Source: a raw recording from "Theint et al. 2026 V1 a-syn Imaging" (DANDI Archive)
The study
Thy1-jRGECO1a mice were injected in primary visual cortex (V1) with alpha-synuclein pre-formed fibrils, which seed aggregates like those of Lewy body dementias, or with a control solution, and imaged awake through a cranial window over the following months.

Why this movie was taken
It is one of many recordings of spontaneous and visually evoked activity, not chosen for what it shows. Awake, head-fixed mouse, upper layers of V1, 5 months after injection; fibrils or control is not stated. jRGECO1a (red calcium indicator, shown in grey) brightens in neurons and their processes when they fire; it does not report aggregates. Left: fluorescence. Right: same field, rise above each pixel's 30th percentile in this clip (dF/F, black 0% to white +63%), smoothed; faint flickering grain is photon noise. By protocol, gratings drifting in one of 8 directions were shown to the opposite eye for 1 s, with 3 s of gray between; onsets and directions are unknown. The clip is 59.6 s from a longer recording: 150 frames, 0.4 s apart, each averaging 4 raw frames (10 Hz). Frames were rigidly aligned; motion in depth and bleaching were not corrected. Pixels are 1.1 µm.

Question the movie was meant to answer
Which neurons and processes in this field change in fluorescence during grating viewing, when, and how strongly?

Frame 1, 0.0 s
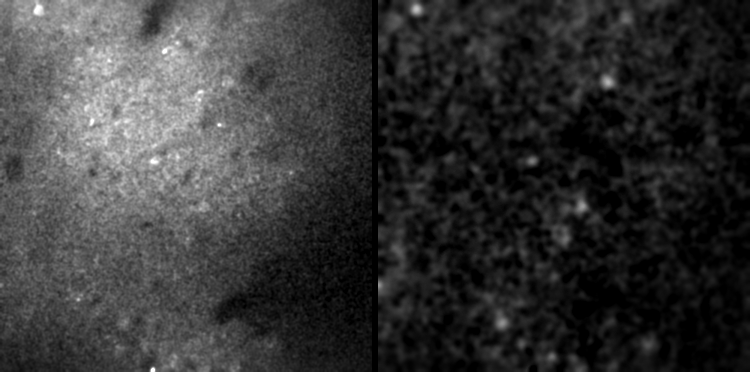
This is the upper cortex of an awake mouse's primary visual cortex, where Thy1-driven jRGECO1a fills mainly excitatory pyramidal neurons. Spikes open voltage-gated calcium channels, and the indicator brightens as it binds the incoming calcium. Its signal outlasts the spikes only briefly: in Thy1-jRGECO1a lines visual responses halve in about 110 to 180 ms (PMC6181368), less than the 0.4 s between frames here. The diffuse glow is mostly neuropil, the intermingled dendrites and axons too fine to resolve. Blood vessels lack indicator and absorb light, so they probably make the larger dark gaps; the small dark holes could be capillaries or unlabelled cell bodies. The compact bright grains may be indicator held in lysosomes, a known feature of this sensor (PMC4846379), or lipofuscin; brightness alone does not make them active, nor are they evidence of synuclein aggregates.

In healthy mouse V1, many neurons prefer particular grating directions, so each stimulus should recruit a different sparse subset. The recording tests which cells respond here, five months after fibrils or control.

At this moment the network is only mildly active. Neuropil across the lit tissue sits about 5% above its baseline, a weak and even lift, and a handful of isolated spots stand clearly above it, including one near the upper corner and two in or beside the central neuropil. They are probably small cell bodies or processes with raised calcium; a single frame cannot show whether they are rising or falling, nor link them to a grating.

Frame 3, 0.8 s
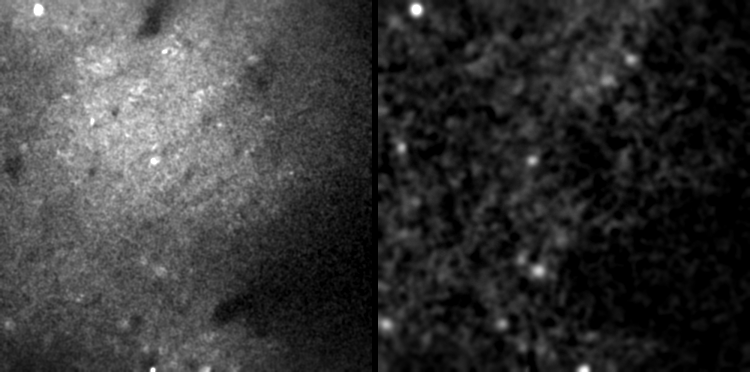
A sparse set of cells is exchanging activity while the neuropil holds its weak lift, and a small shift in depth probably adds to the exchange. Between 0.4 and 0.8 s, several compact grains in the central neuropil faded while others appeared together, and the fine texture changed too. Stable deposits of indicator or lipofuscin would not do that, but a new focal plane would.

The body at the lower margin of the central neuropil held to 0.4 s, then lost most of its signal by 0.8 s. In this kind of mouse jRGECO1a responses halve in under 0.2 s (PMC6181368), so calcium clearance could do this in one step; leaving focus is possible but not required. A pair of spots below it and several near the field's edges rose in the same step and could be firing or entering focus.

The bright body near the upper corner climbed modestly over all three frames without moving, as a neuron taking up calcium would. Neuropil lifted slightly further only in a patch beside the upper vessel, with no field-wide recruitment to suggest a strong grating response.

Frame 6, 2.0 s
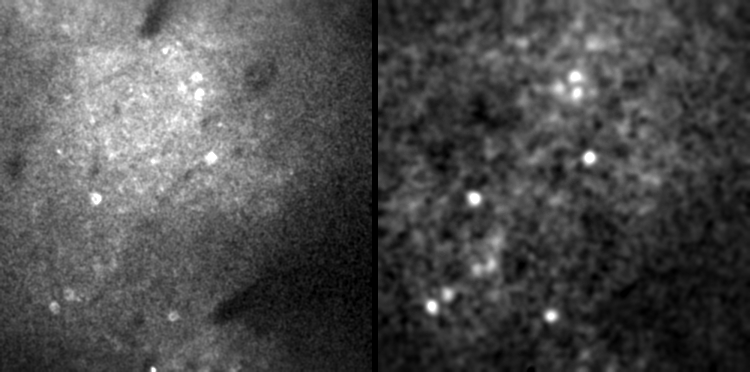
About seven or more ring-shaped or round cell bodies stand out at 2.0 s, with a broad neuropil lift of about 18%, after a quieter spell at 1.2 and 1.6 s. The dim centres fit nuclei, which largely exclude this indicator, so these are probably neuronal somata rather than deposits. Firing is possible, but focus also shifted: the lower vessel's dark outline lengthened, while persistent grains and small dark holes in the neuropil faded. Somata entering the plane would brighten just as abruptly, and different neuropil would change the background.

The best candidate for real calcium entry is one cell in the upper trio: it rose alone at 1.6 s, before the shift, and stayed bright at 2.0 s beside its neighbours. A grating, or the arousal that accompanies movement in awake mice, could drive such recruitment; one frame cannot separate them.

The bright corner body fell to less than half its signal by 1.2 s and reached baseline by 1.6 s. That graded loss is what calcium clearance would produce, so it is a fair candidate for having fired earlier.

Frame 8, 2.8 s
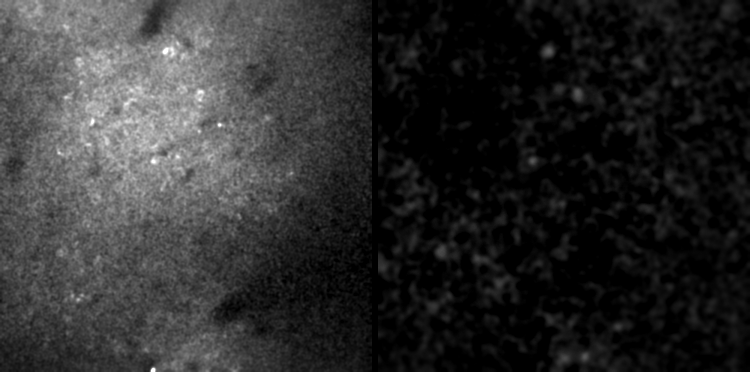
Calcium is probably clearing from the burst of somata seen at 2.0 s, while the tissue also slides back toward its earlier depth. Five of the brightest bodies fell to roughly a third to half of their peak by 2.4 s and to about a quarter or less by 2.8 s, and the neuropil fell alongside, from about 18% to 8% to baseline. A shared, graded decline over two frames is what jRGECO1a would show after a burst of spikes; in Thy1 lines its responses halve in under 0.2 s (PMC6181368).

Depth motion contributes as well. By 2.8 s the fine grains and small dark holes have returned to the central neuropil, and the lower vessel's outline has shortened and blurred again, none of which calcium leaving neurons would cause. The fall is therefore not a clean measure of the decay.

In the upper trio, one cell lost most of its signal at 2.4 s while its close neighbour stayed bright, so the two probably fired at different times. That neighbour's signal, spanning 1.6 to 2.4 s and fading at 2.8 s, remains the best candidate for a calcium transient. Nothing here ties it to a grating.

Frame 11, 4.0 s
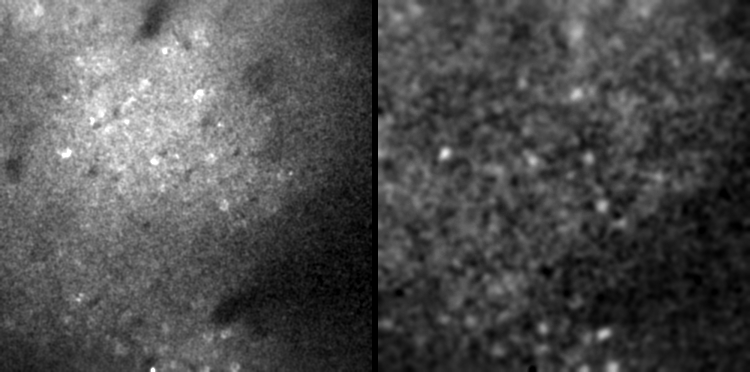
Neuropil calcium has probably risen across much of this cortex, a strong candidate for a network-wide response. The tissue was still quiet at 3.2 s. At 3.6 s the background lifted in one step across the field, and at 4.0 s it stands about 18% above baseline while the large vessels keep nearly the same outlines. Many dendrites and axons taking up calcium together would do this. Unlike the burst at 2.0 s, the texture between active spots stayed much the same from 3.6 to 4.0 s, so the lift is less likely to be a change of plane.

Two small bodies in the central neuropil, faintly raised since 2.8 s, stayed in place and strengthened with the background, as firing neurons might; the upper one is the trio cell that was bright from 1.6 to 2.4 s. A body toward the side of the field brightened sharply only at 4.0 s, along with several lower ones, so recruitment looks staggered.

Small depth changes may still contribute, since one of the grains beside the upper vessel faded. A grating or a rise in arousal could drive the broad increase; without stimulus times, neither can be assigned.

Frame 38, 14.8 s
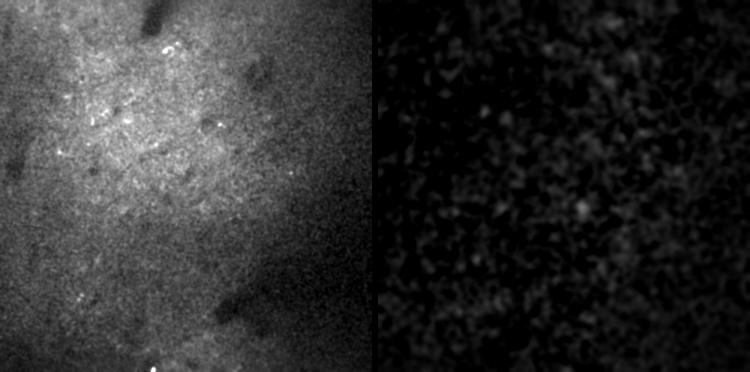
The broad neuropil calcium rise seen at 4.0 s is over, and a second, smaller one has come and gone. Dendrites and axons stayed about 13% up at 4.8 s, then fell to baseline at 5.2 s and about 7% below it at 5.6 s. The vessels dimmed too, so that undershoot is not only calcium; more blood in the light path is one candidate, since gratings dim even GFP in V1 (PMC12119086). Neuropil then climbed again to about 13% at 8.0 s and faded by 9.6 s. That is 4 s after the first peak, the interval between gratings. Near 12.0 s it barely rose.

Sparse bodies followed their own timing. The upper-trio cell stayed bright to 4.8 s. The body near the upper corner shone at 8.0 and 8.4 s, weakened at 8.8 s and was gone by 9.2 s. Three brightened together at 12.8 s, in quiet neuropil, held to 13.2 s and had lost most of their signal by 13.6 s. One central body grew from 14.0 to 14.4 s and is almost extinguished now. Thy1-jRGECO1a responses halve in under 0.2 s (PMC6181368), so these losses fit calcium clearance and need no focus shift, though the trio's abrupt onset could include one.

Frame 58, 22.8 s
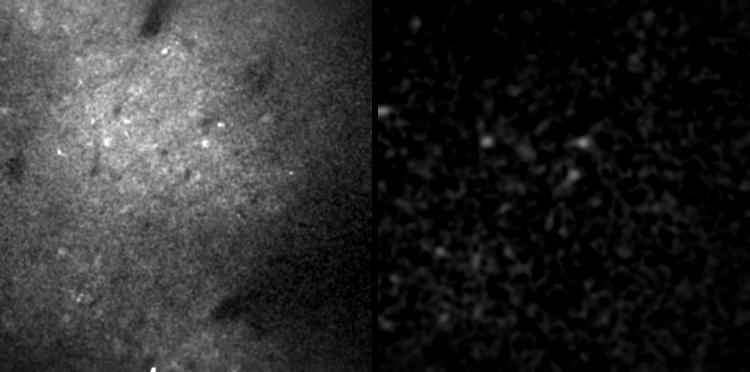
The cortex is mostly quiet again at 22.8 s, but the interval held two broad neuropil rises and the strongest cellular calcium candidate so far. Dendrites and axons brightened by about 11% at 16.0 s and about 10% at 20.0 s. With the earlier peaks at 4.0 and 8.0 s, all fall on a 4 s grid, as grating responses would. By 20.4 s the second lift remained mainly in the upper part, and by 20.8 s it was gone. After the first, the whole field dipped about 9% below baseline at 17.2 s.

The body near the upper corner, bright also at 8.0 s, shone intensely at 20.0 and 20.4 s, weakened at 20.8 s and was lost by 21.2 s. That graded fade fits calcium being cleared after a burst of spikes. Another at the lower margin of the central neuropil peaked at 16.0 s and faded in place through 16.8 s. A different body nearby shone from 18.8 to 19.2 s, between the rises, so activity was not all simultaneous.

The three central bodies now raised are weak, near 25 to 30%, and appeared since 22.4 s; brief firing and a small focus change both remain possible.

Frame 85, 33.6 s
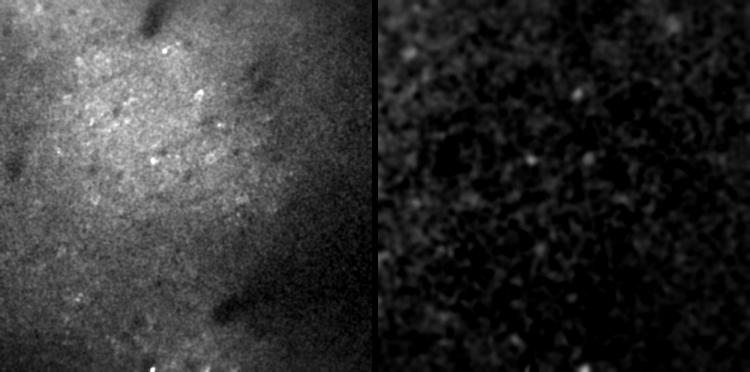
Three more neuropil calcium rises have passed, all on the same 4 s grid: a small one at 24.0 s, about 11% at 28.0 s, and the largest at 32.0 s, about 18%, with a second hump at 33.2 s before the fall to near baseline. Between them the field dipped 9 to 12% below baseline at 25.2 and 27.2 s.

Single cells give the clearest transients so far. A ring-shaped soma at the side of the central neuropil went from baseline to one of the strongest signals at 27.6 s, peaked at 28.0 s and faded through 28.8 s. A lower body followed the same course, and a member of the upper trio faded sooner. At 32.0 s the body at the lower margin of the central neuropil nearly doubled in brightness, was as strong at 32.4 s and then declined. A small central cell stayed raised from 32.0 to 33.2 s and is dimmer in place now. These graded falls fit calcium clearing after spikes.

Several bodies bright at 32.0 s, including the upper-corner and lower-margin ones, were also raised at the start of the clip. That is 32 s, or eight grating intervals, so the same stimulus direction may have come round again; one repeat could still be chance.

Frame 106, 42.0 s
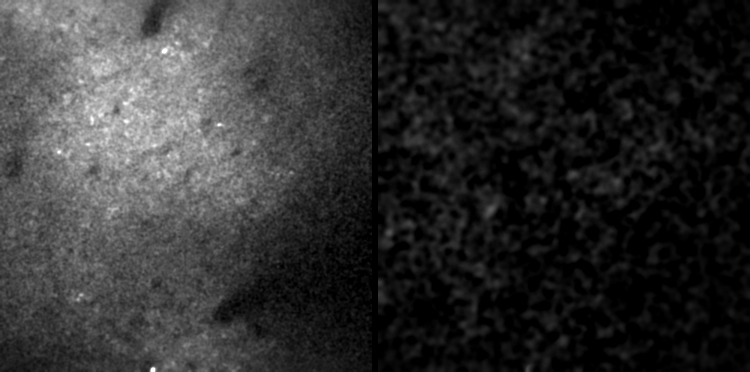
The network is quiet again at 42.0 s after two more broad neuropil rises and one long cellular signal. Dendrites and axons peaked near 18% at 36.0 s and 12% at 40.0 s. Each peak was followed about 1.2 s later by a dip 11 to 12% below baseline across the whole field, vessels included, so something besides calcium, such as blood volume or depth, also changed.

The ring-shaped soma at the upper edge of the central neuropil, the trio cell of the first seconds, rose from 33.2 s and stayed strongly bright from 34.0 to 39.2 s, then waned through 40.0 s. It dimmed at 36.8 and 37.2 s with the whole field, though more deeply, so motion or a pause in firing could add to the gap. Activity this long outlasts a 1 s grating.

The recruited cells repeat. At 36.0 s this soma, the body toward the side and the one beside the lower vessel were bright, as at 4.0 s; at 40.0 s the upper-corner body, a smaller one in the upper neuropil and a lower process were bright, as at 8.0 s. In both cases the match was 32 s earlier, eight gratings back, which fits direction-selective cells meeting the same stimulus again better than chance focus shifts.

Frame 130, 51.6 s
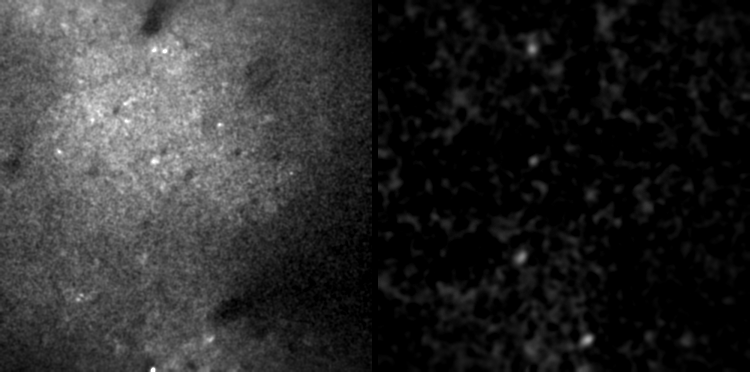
The network is quiet again at 51.6 s after one strong neuropil rise and several weak ones. Near 44 s, where a grating response was due, dendrites and axons rose only about 6%, at 43.6 s. They jumped about 13% at 48.0 s and were back down by 48.8 s. A milder lift, strongest on the side away from the lower vessel, began around 50.0 s, peaked near 50.8 s at about 7% and was gone by 51.6 s. Coming almost 3 s after the main peak, it suggests that spontaneous activity, arousal or depth motion adds to any grating response.

The weak 44 s cycle still recruited particular cells: the three separate bodies that brightened together at 12.8 s did so again at 44.8 s, in quiet neuropil, 32 s later. The body at the lower margin of the central neuropil peaked at 48.0 s and faded in place through 49.2 s, as calcium clearing after spikes would produce; it was bright at 16.0 s, again 32 s before. A fixed cycle of eight directions would explain both repeats.

The isolated spots now raised are weak. One is a small body beside the bright grain near the upper vessel; it may have entered focus or taken up calcium.

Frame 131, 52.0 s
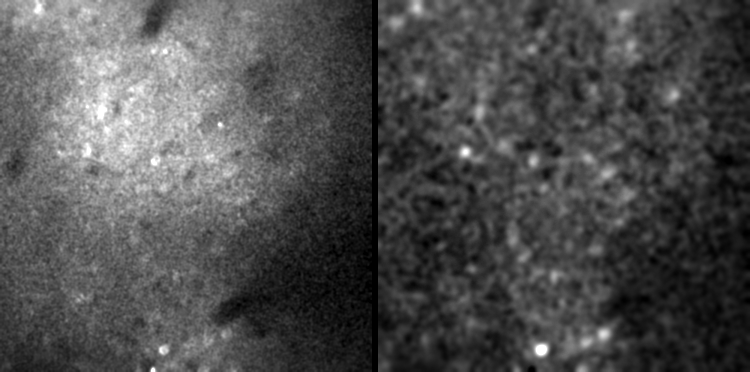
Another broad neuropil calcium rise has begun: dendrites and axons across the field, near baseline at 51.6 s, stand about 18% up at 52.0 s. Coming 4 s after the 48.0 s rise, it continues the grid seen through most of the clip and further supports grating-locking. Arousal or movement evoked by each stimulus would keep the same rhythm, however.

A few cells stand well above this lift. A ring-shaped soma near the lower edge, with its nucleus dim, went from baseline to more than double its brightness; a body beside the lower vessel, a compact one at the side of the central neuropil and the one near the upper corner also brightened. A burst of spikes can raise jRGECO1a this quickly. The lower-edge, vessel-side and upper-corner bodies were also raised at 20.0 s, 32 s ago, so the set is not random.

Depth motion probably adds to it: the fine texture between active cells changed unusually strongly in this step, and the lower vessel's outline sharpened, so these bodies may partly have entered focus. The small central body, already raised at 51.6 s, stayed in place. The coming decay should help separate firing from refocusing.

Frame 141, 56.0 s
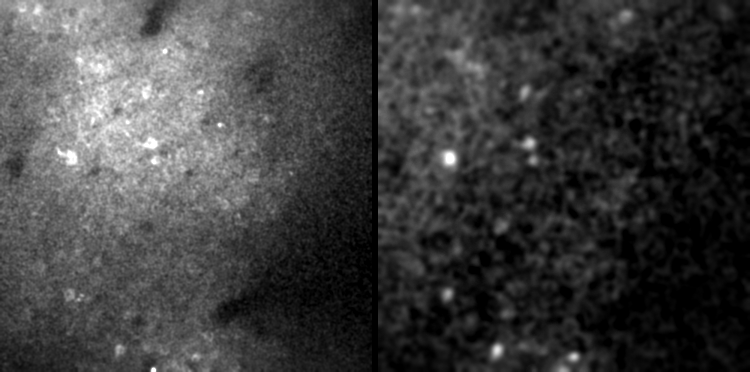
Network calcium from the 52 s rise has cleared, and another neuropil rise is present at 56.0 s. Dendrites and axons dimmed from about 18% to 12%, 10% and 3% between 52.0 and 53.2 s and reached baseline by 53.6 s, a graded fall that fits calcium clearing. The new lift is faint at 55.2 s and about 11% at 56.0 s, mainly in the upper neuropil and toward the side away from the lower vessel. It follows the 48 and 52 s rises at the same interval.

The decay test favours firing for several cells. The upper-corner body faded over three frames to baseline at 53.6 s, and a body in the upper neuropil that peaked at 52.4 s did the same. The lower ring-shaped soma stayed bright through 52.8 s and had lost most of its signal by 53.2 s. The compact body beside the central neuropil was mostly gone by 52.4 s. Thy1-jRGECO1a responses halve in under 0.2 s (PMC6181368), so even these steps allow clearance.

Most strong bodies now are in new positions. The strongest, at the side of the central neuropil, and one near the lower edge were both raised at 24.0 s, 32 s earlier, as direction-selective cells in a repeating stimulus cycle would be. The small central body faded after 52 s and has returned in place.

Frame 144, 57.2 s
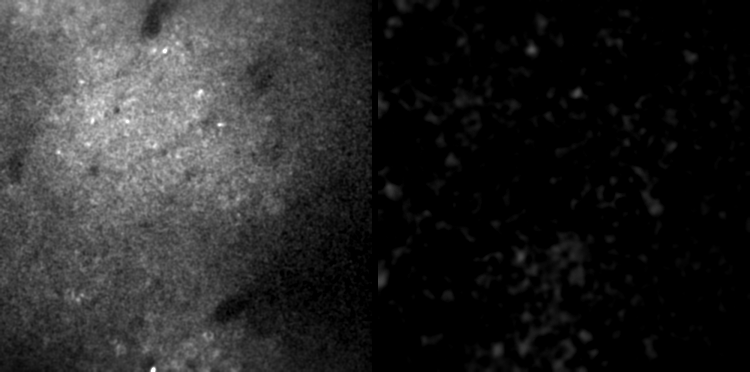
The 56.0 s neuropil rise has ended, and calcium clearance is enough to explain it. Dendrites and axons were still raised at 56.4 s, only modestly weaker than at 56.0 s, then fell to baseline by 56.8 s and remain there now, slightly below it.

The brightest body, beside the central neuropil, fell to about half by 56.4 s and close to baseline by 56.8 s. That graded loss is well within what jRGECO1a allows in this kind of mouse, so it is a good candidate for firing. The central body next to the small one and the body near the lower edge stayed bright at 56.4 s, the lower one slightly brighter than before, and then fell with the neuropil. The cells therefore probably stopped firing at different times.

The small body beside the bright grain near the upper vessel is visible again, as at 51.6 s, and was lost at 56.0 s. It may move in and out of focus, but it is a single structure, and the texture elsewhere changed no more than usual in these steps. A change of plane is therefore a weaker explanation for the end of this rise than clearance.

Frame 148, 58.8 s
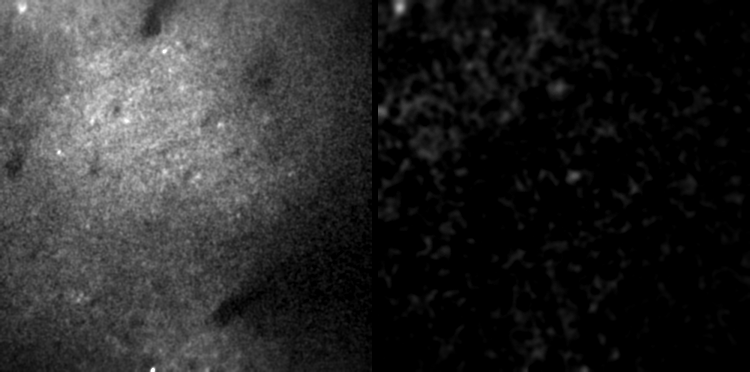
The network produced at most a slight neuropil lift between the suspected grating responses. Dendrites and axons climbed from just below baseline at 57.2 s to about 3% above it at 58.4 s on average, and about 6% on the side away from the lower vessel, and were back at baseline by 58.8 s. Like the 50.8 s lift, it came more than 2 s after a main peak and on the same side, so it may be weak spontaneous or arousal-linked activity, a late stimulus effect, or simple recovery from the dip that follows many peaks.

Single cells were more decisive. One below the central neuropil climbed in place from faint at 57.6 s to a peak at 58.0 s, was slightly weaker at 58.4 s and was lost by 58.8 s, a plausible burst of firing followed by clearance. A central body was bright only at 58.4 s, at a moment without a broad response, and fell to about a third by 58.8 s. Such losses within 0.4 s are expected of jRGECO1a in Thy1 lines (PMC6181368). Some grains also faded in that step, so a small depth change may have added to them, and no exact decay time can be read.

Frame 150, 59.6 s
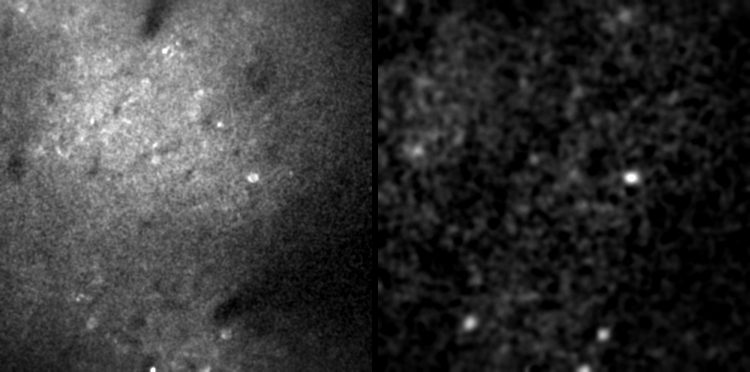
A mild neuropil calcium rise is probably under way as the clip ends. Dendrites and axons lifted across much of the lit tissue at 59.2 s and stand about 6% up at 59.6 s. A peak near 60 s would continue the 4 s series, but recording stops before it can be seen.

Cells join unevenly. One body beside the lower vessel was raised at 59.2 s and strengthened in place, while another low in the field climbed from faint to bright; both are plausible firing neurons. The strongest, a ring-like body at the side of the central neuropil, appeared only at 59.6 s. It is the soma that was strongest at 27.6 to 28.4 s, 32 s earlier, so a repeated visual response is more likely than a chance change of focus, though the lower vessel's outline also changed.

Overall, the clip shows neuropil rises at nearly every multiple of 4 s, each joined by a sparse set of cells, and many of those cells return after 32 s, the time needed for eight gratings. Responses to a repeating series of directions are the simplest explanation. Arousal and depth motion add to the signal, and nothing here separates fibrils from control.

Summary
Pyramidal neurons in V1 admit calcium when they spike, and jRGECO1a brightens in their somata, dendrites and axons. Here brief neuropil rises, mostly about a second long and 8 to 18% high, were joined by sparse, changing sets of cells. They peaked at 4, 8, 16, 20, 24, 28, 32, 36, 40, 48, 52 and 56 s, with little response near 12 and 44 s. Only the equally large rise at 2.0 s, with a clear focus change, and weaker lifts such as 50.8 s fell off this 4 s grid. Four seconds is the stimulus cycle, and a spontaneous-activity recording from another mouse showed no such rhythm.

The active cells also repeated. After 32 s, eight gratings later, 44% of active spots were active again, against about 24% at a typical delay. Many cells faded in one or two frames; in Thy1-jRGECO1a lines responses halve in 110 to 180 ms (PMC6181368), so such losses do not by themselves imply motion. Tissue motion in depth probably did add to a few steps (near 0.8, 2.0 and 52.0 s).

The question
Largely, though grating onsets and directions are not recorded. Neuropil across the field rose together, well below the strongest bodies. Particular cells answered particular cycles: the upper-corner body at 8 and 40 s and at 20 and 52 s; the body beside the lower vessel at 4, 20, 36 and 52 s; the one at the lower margin of the central neuropil at 16 and 48 s; the ring-shaped soma at the side of the central neuropil at 28 and 59.6 s. The last two rose by about 75 to 90% at their peaks; others reached the display ceiling and are underestimated. Tuning to a named direction and any fibril effect cannot be determined.

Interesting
1. Cell patterns recur after 32 s. In 11 of 12 comparisons between cycles, the best match was the cycle 32 s away, and the same recurrence appeared in three of four other grating recordings, including two earlier sessions of this mouse, but not in the spontaneous one. Eight directions shown in a fixed order to direction-selective cells would explain it. High confidence in the recurrence, moderate to high in the cause. Test: align to the stimulus log.

2. Neuropil rose little near 12 and 44 s, which are 32 s apart, so one direction may drive this field weakly. The same three bodies brightened just after both, at 12.8 and 44.8 s, in quiet neuropil. Moderate confidence, from two repeats. Test: average many trials by direction, with pupil size and running.

3. One ring-shaped soma at the upper edge of the central neuropil stayed strongly bright from about 34 to 39 s, across two stimulus cycles, with a dip near 37 s when the whole field dimmed. That outlasts a 1 s grating, so sustained firing is likely. Moderate confidence. Test: depth-corrected imaging with stimulus times.

4. Several peaks were followed about 1.2 s later by a dip 7 to 12% below baseline across the field, vessels included (5.6, 17.2, 25.2, 37.2, 41.2 s). Blood-volume changes are a candidate, since gratings dim even GFP in V1 (PMC12119086), though depth motion or reduced calcium could contribute. Low to moderate confidence. Test: image a calcium-insensitive fluorophore alongside.

